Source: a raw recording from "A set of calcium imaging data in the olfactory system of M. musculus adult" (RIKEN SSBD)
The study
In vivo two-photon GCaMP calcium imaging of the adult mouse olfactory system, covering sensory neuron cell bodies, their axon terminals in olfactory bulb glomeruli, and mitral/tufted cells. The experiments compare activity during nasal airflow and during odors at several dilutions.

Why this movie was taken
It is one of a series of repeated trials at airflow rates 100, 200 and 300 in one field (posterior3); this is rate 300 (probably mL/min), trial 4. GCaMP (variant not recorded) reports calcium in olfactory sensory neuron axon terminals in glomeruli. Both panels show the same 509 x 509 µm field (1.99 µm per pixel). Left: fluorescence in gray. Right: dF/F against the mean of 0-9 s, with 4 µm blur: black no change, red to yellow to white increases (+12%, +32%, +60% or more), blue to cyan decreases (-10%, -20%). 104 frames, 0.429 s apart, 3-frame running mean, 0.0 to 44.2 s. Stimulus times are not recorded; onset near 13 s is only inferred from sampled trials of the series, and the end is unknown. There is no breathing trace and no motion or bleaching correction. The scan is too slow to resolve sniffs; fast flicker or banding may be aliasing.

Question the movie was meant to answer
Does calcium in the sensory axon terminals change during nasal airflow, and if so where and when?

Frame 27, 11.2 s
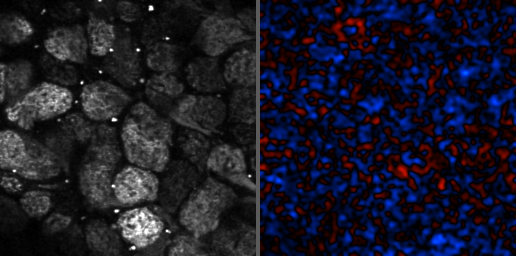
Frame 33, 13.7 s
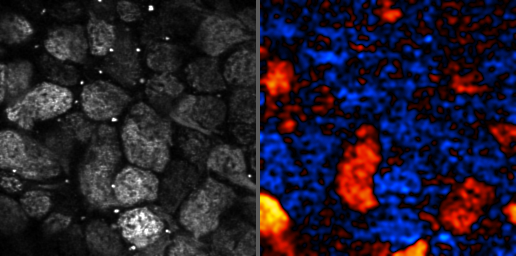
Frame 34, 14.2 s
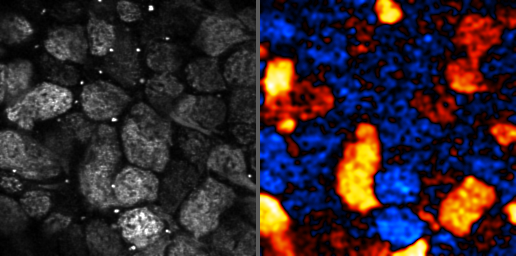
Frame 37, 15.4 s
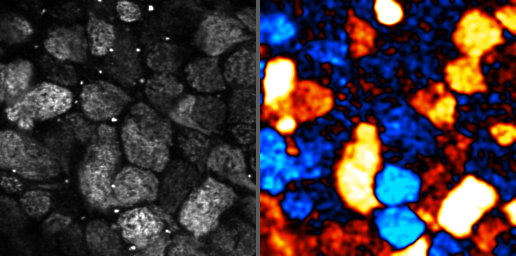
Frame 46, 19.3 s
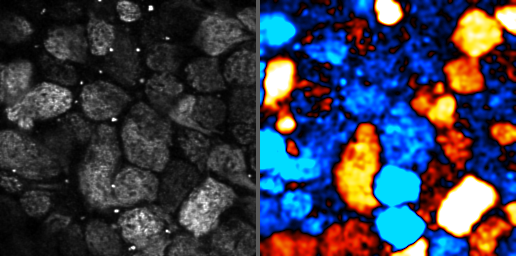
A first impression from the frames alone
One channel leads, peaks within about a second and then inverts to suppression while flow seems to continue. Seen: it rises first (about +15% at 13.3 s, +40% at 14.2 s), is falling by 15 s while others climb, loses its rise by 16.3 s and reaches about -11%. Inference: it acts like a detector of flow onset or pressure change, or of a brief odor pulse flushed from the tubing; fast receptor adaptation or strong presynaptic feedback could give the undershoot. It also leads in other trials, so a chance event is unlikely.

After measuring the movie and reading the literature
Airflow briefly excites, then dims, one glomerulus
In one input station of a mouse's smell centre, the nerve endings brightened for about a second at the start of nasal airflow in all six recordings, then in the five at medium or strong flow became dimmer than at rest for the rest of the flow and longer.

What could not be tested comes first. No odor sensor, clean-air control, drug, flow ramp or breathing trace is available, and one trial each at rates 100 and 200 was opened, so the cause and any rate law are untested. Everything concerns one glomerulus in one field.

Olfactory sensory axons of one receptor type converge on one glomerulus. Most responding glomeruli here either brighten or dim during nasal airflow; the dim lower-left one does both. In the main movie it reaches +38% at 14.2 s, is back at baseline by about 16.7 s and falls to -13% near 24.5 s, while sustained neighbours stay up to about 25 s. The transient occurs in 6 of 6 movies and the inversion in 5 of 6: all four at 300, the one at 200, not the one at 100.

After the 3-frame mean was undone, this glomerulus was at or within 6% of its maximum in the first responding frame in 6 of 6 movies, whereas six other rising glomeruli were at half or less. Same-row neighbours are slower, so scan order is not the reason. An earlier onset is not resolved: in three movies others also begin in that displayed frame. Averaging, clipping, drift, repeated frames and trial brightness cannot produce the reversal.

The interpretation needs narrowing. Before flow the resting level varied nearly twofold across the 300 trials, but late in flow it was similar (CV 0.25 against 0.12; 0.23 against 0.15 after rescaling). The inversion looks like loss of ongoing activity. At 100 the glomerulus had a similar rise but settled above baseline, although it began near the level of one 300 trial.

Several measurements go against a neat story. The rise above baseline varied from 11 to 57 units; the late level was highest in the main movie; and two purely suppressed neighbours did not show the same rate dependence, one falling to about 0.6 of baseline at every rate. So I no longer propose one suppression shared across the field.

A pure change detector predicts return to baseline in steady flow, which is not seen. Feedback triggered by the transient predicts undershoot at 100, which is absent during flow. A flushed odor bolus may explain the transient, though it did not last longer in the slower trial. Adaptation, lateral presynaptic inhibition and loss of an ambient odor remain open.

Uneven resting activity and glomerulus-specific airflow effects are known, as is suppression in sensory terminals by odors. What is left is this channel's time course. I found it in no paper I could open, but Iwata et al. 2017, the likely source, could not be read and may plot it.

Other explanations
Pure flow-change detector (about 15%). For: fast transient 6/6. Against: it holds below baseline in 5/6 and above it in 1/6 in steady flow; no rise at flow end in 4/4 trials at 300. At 100 there is a dip to 52 then a rise to about 68; at 200 a recovery toward baseline. Decisive test (ramps, steps) not possible.
Brief odor or ambient-air bolus (about 20%, for the transient only). For: very early and about 1 s. Against: a tubing bolus should last about 3 times longer at 100 than at 300, yet excess over plateau at 100 is gone within about 4 frames, no slower than at 300 (one trial at 100); does not explain 10 s of suppression. Odor sensor needed.
Washout of an ambient ligand supporting resting activity (about 25%, suppressed phase). Fits slow recovery and dependence on prior level; untested.
Presynaptic inhibition (about 20%, suppressed phase). Feedback set off by the transient alone is disfavoured by 100_1 (similar rise, no undershoot during flow); lateral inhibition remains possible. Untested.
Receptor adaptation or after-suppression (about 20%, suppressed phase). Untested; 100_1 must be explained by rate.
Artefact (under 3%): motion, scan order (same-row glomeruli are later), clipping, averaging, trial-wide brightness and bleaching checked in checks.

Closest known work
Nearest opened: PMC13116878. Same: resting activity and airflow effects differ between glomeruli; it reports that earlier work found airflow responses in about 50% of glomeruli. Differs: no transient-then-suppressed glomerulus in the passages read. Left as new: this one channel's time course and its different late sign in one trial at 100.
PMC7335155 (opened). Same: inhibitory responses in OSN terminals, with GABA-B/D2 discussed. Differs: odors in a constant 100 mL/min carrier.
PMC12506969 (opened): airflow discrimination and bulb inhibitory network, not OSN terminals in the passages read.
PMC7378796 (opened): sniff-locked OSN input, no flow steps in the passages read.
PMC9352350 (opened): OSN odor map, no undershoot in the passages read.
PMC4994068 (abstract only): presynaptic GABA in fly OSNs sharpens odor edges.
PMC8691435 (abstract only): clean-air pulses give complex glomerular patterns in bees.
Connelly 2015 (PMC4299258) and Wu 2017 (PMC6596515) could not be opened.

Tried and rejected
Raster order as the cause of the lead (same-row glomeruli are later). A resolved onset lead (others rise in displayed frame 32 in 3/6). Percent undershoot as a measure of response strength (it varies with baseline). A fixed transient height (rise varies 11-57 units). A suppression shared in the same rate-dependent form by neighbours. Gray-floor clipping or trial brightness as the cause of the similar low level. Other biphasic glomeruli: LL is the only large repeated patch; small weak patches recur near (52,4), (52,100) and (84-92,100), given as (y,x).

